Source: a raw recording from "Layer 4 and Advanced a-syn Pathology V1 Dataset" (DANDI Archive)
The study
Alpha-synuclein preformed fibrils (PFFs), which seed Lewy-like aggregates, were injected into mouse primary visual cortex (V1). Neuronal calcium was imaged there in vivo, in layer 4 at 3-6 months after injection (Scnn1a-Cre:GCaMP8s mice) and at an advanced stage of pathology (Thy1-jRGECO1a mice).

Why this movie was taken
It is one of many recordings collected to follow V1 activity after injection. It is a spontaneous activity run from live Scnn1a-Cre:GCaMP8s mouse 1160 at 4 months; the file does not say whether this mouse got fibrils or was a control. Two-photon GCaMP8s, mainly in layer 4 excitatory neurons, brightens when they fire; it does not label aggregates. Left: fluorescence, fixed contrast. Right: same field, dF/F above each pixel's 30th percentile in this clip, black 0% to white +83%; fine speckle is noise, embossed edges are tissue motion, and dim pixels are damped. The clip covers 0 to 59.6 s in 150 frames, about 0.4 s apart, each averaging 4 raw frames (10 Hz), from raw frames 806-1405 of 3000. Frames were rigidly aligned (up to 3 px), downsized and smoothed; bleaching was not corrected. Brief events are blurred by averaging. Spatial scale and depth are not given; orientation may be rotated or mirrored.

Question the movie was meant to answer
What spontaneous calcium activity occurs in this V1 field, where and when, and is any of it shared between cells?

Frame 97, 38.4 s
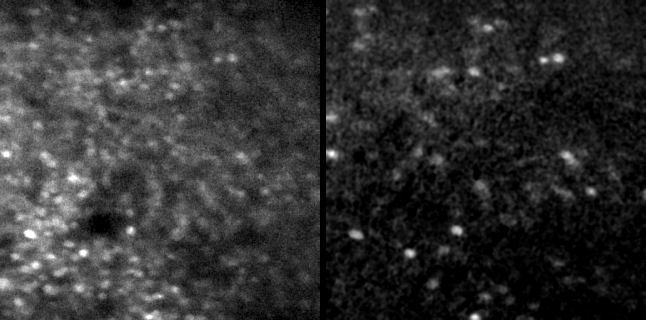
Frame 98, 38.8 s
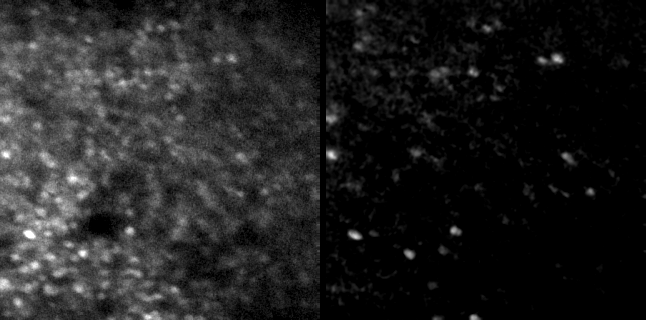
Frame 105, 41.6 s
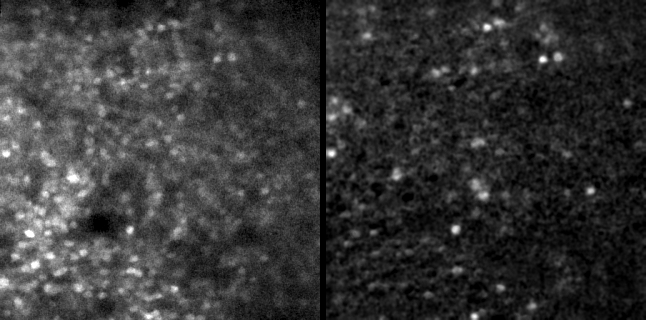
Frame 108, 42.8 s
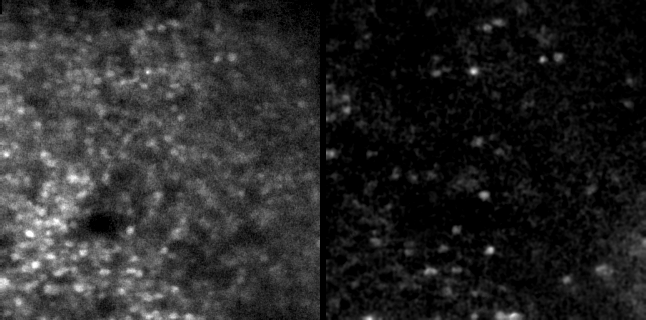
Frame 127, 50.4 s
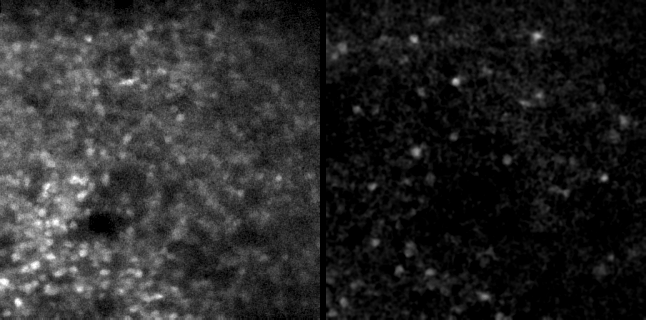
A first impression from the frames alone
Diffuse signal tilts from the distant side to the cluster and dim-region side at two changes of active neurons. Seen: at 38.4-38.8 s the diffuse dF/F is strongest on the distant side, but by 42.4-44.0 s the residual lies in the lower cluster and dim-region corner. The pattern recurs: distant side at 54.4-54.8 s, opposite side by 55.6-56.4 s. Each time, active somata also move toward the cluster. Inference: either regional neuropil drive travels with the active cells, or focus tilts and makes whole regions look active. The second would undermine the regional shifts in the notes.

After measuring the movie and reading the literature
Background glow often follows local cell activity
Twice in one minute the dim glow between neurons in one patch of mouse visual cortex swung from one side of the view to the other as active cells appeared on that second side; local nerve-fibre activity is the likelier cause, but a focus change was ruled against for only one of the two swings.

The test that would settle this, a measurement of focal depth, cannot be run: there is no z-stack or second colour. For one of the two swings the best substitute is inconclusive.

Layer 4 neurons sit in a mesh of axons and dendrites that also carries the calcium indicator. Its glow between cell bodies reports many processes at once, plus some out-of-focus light. The first reader saw this glow swing across the field twice and asked whether it was local drive or a tilting focus.

The swing is there in 2 of 2 named events. With somata masked, the vertical slope went from -7.3 points per half field at 38.4 s, and -3.6 at 42.0 s, to +10.3 at 43.6 s; then from -5.6 at 54.8 s to +5.9 at 55.6 s. At 43.6-44.0 s both halves are below median; the lower side only dimmed less.

Cells moved too. Active somata went from 16 to 4 in the upper half and 8 to 18 in the lower half in the first event. In the second the lower half rose from 20 to 34 but the upper hardly changed, 19 to 17. Glow tilt and soma tilt correlate at 0.70, and at 0.49 without both events. They step the same way in 9 of 11 large steps.

Is it optical? Quiet cells are the probe: a change scaling the tissue should scale their contrast. Over this clip, 97 low-activity cells do not follow the tilt (slope 0.08, CI -0.36 to 0.56; injected tilt recovered). Event 1 excludes such scaling; event 2 does not. Their contrast also fell in both halves at both events, with a slight fall in image match, so some field-wide optical or motion change may come with them. Contrast over all less-active pixels does follow the tilt. In the other movies quiet cells follow the tilt to some degree in 5 of 5, so the argument against optics holds for this clip only. Light from active cells off the plane fits everything.

The coupling is clear in 2 of 5 other movies, borderline in a third by the stricter null, and absent in another run of the same mouse.

Seen: a regional glow that tilts with regional cell activity. Untested: that it is neuropil, shared drive, or direction of cause. No lead over somata survives and no consistent wave appears. Averaging could hide onset order but not create a tilt lasting seconds; uncorrected axial motion could.

Neuropil that varies smoothly and correlates with cells is described in V1 layer 2/3 (PMC5519560); this adds a spontaneous example from a layer 4-targeted line. No source paper was found, and fibril status is unrecorded. In practice, the regional shifts should not be dismissed as focus, nor read as cell activity without local neuropil subtraction.

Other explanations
1. Tilted focus or regional axial motion as main cause, about 18%. For: event 2 not excluded; slight fall in image match and low-activity contrast at both events; quiet cells follow the tilt in 5 of 5 other movies. Against: slope 0.08 over this clip; event 1 excluded as a multiplicative tilt; tilt does not follow local image match (r -0.15); a mild half-frame blur leaves mean F unchanged. A z-shift into differently bright background need not act multiplicatively and is not excluded in either event.
2. Scattered or out-of-focus light from active cells off the plane as sole cause, about 15%. Additive, smooth and region-bound, so it fits every test; near and far pixels agreeing excludes only in-plane spill from detected cells. It would still be regional neural activity.
3. Blood-volume or illumination change, about 5%. Large changes within 0.4 s argue against blood volume, but it may contribute to the field-wide part.
4. Display, baseline or rolling-shutter artefact: rejected. The tilt is present in linearised left-panel data with a median baseline and lasts over several averaged frames.

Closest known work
Nearest: PMC5519560 (opened by passages): mouse V1 layer 2/3 neuropil is coherent over 200 um with correlation falling slowly with distance, and neuropil-to-cell correlation exceeds cell-to-cell. Same: smooth neuropil related to cells. Differs: visual stimulation, layer 2/3, OGB/GCaMP6s, no tilt reversal tracked with soma location. Left as new: only a spontaneous, layer 4-targeted GCaMP8s example with two side-to-side reversals.
PMC9950142 (opened): layer 2/3 neuropil calcium tracks LFP under anaesthesia; no spatial tilt.
PMC6338468 (opened): striatal cholinergic neuropil precedes somatic events; we find no lead.
PMC7318612 (opened): z-motion of microns creates false signals in V1; the focus rival.
PMC8643497 (opened): raised spontaneous activity and synchrony in S1 layer 2/3 after fibrils; neuropil treated as contamination.
PMC8632658 (opened, only the abstract came back): cortical waves by two-photon with LFP; relevant only to the sweep reading.

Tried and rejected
Neuropil lead over somata: an early measure peaked at +0.4 s (0.70 against 0.68 at zero), deconvolved soma signals at zero lag in this clip. Consistent travelling direction: lags vary in sign. In-plane motion as cause. Spill from detected somata. Fine-map repeat test: r 0.07 but null -0.40 to 0.33, too weak to use. Raw-frame, full-recording test proposed by the first reader: not possible, only 4-frame averages of 600 of 3000 raw frames. Same field in rec_16239016: no convincing alignment (0.077). Fibril effect: not testable. Could processing have made it? Rigid alignment, averaging and smoothing cannot make a several-second regional tilt, but averaging hides fast motion and onset order, non-rigid and axial motion were not corrected, and the 60 s excerpt limits the count to two large reversals.

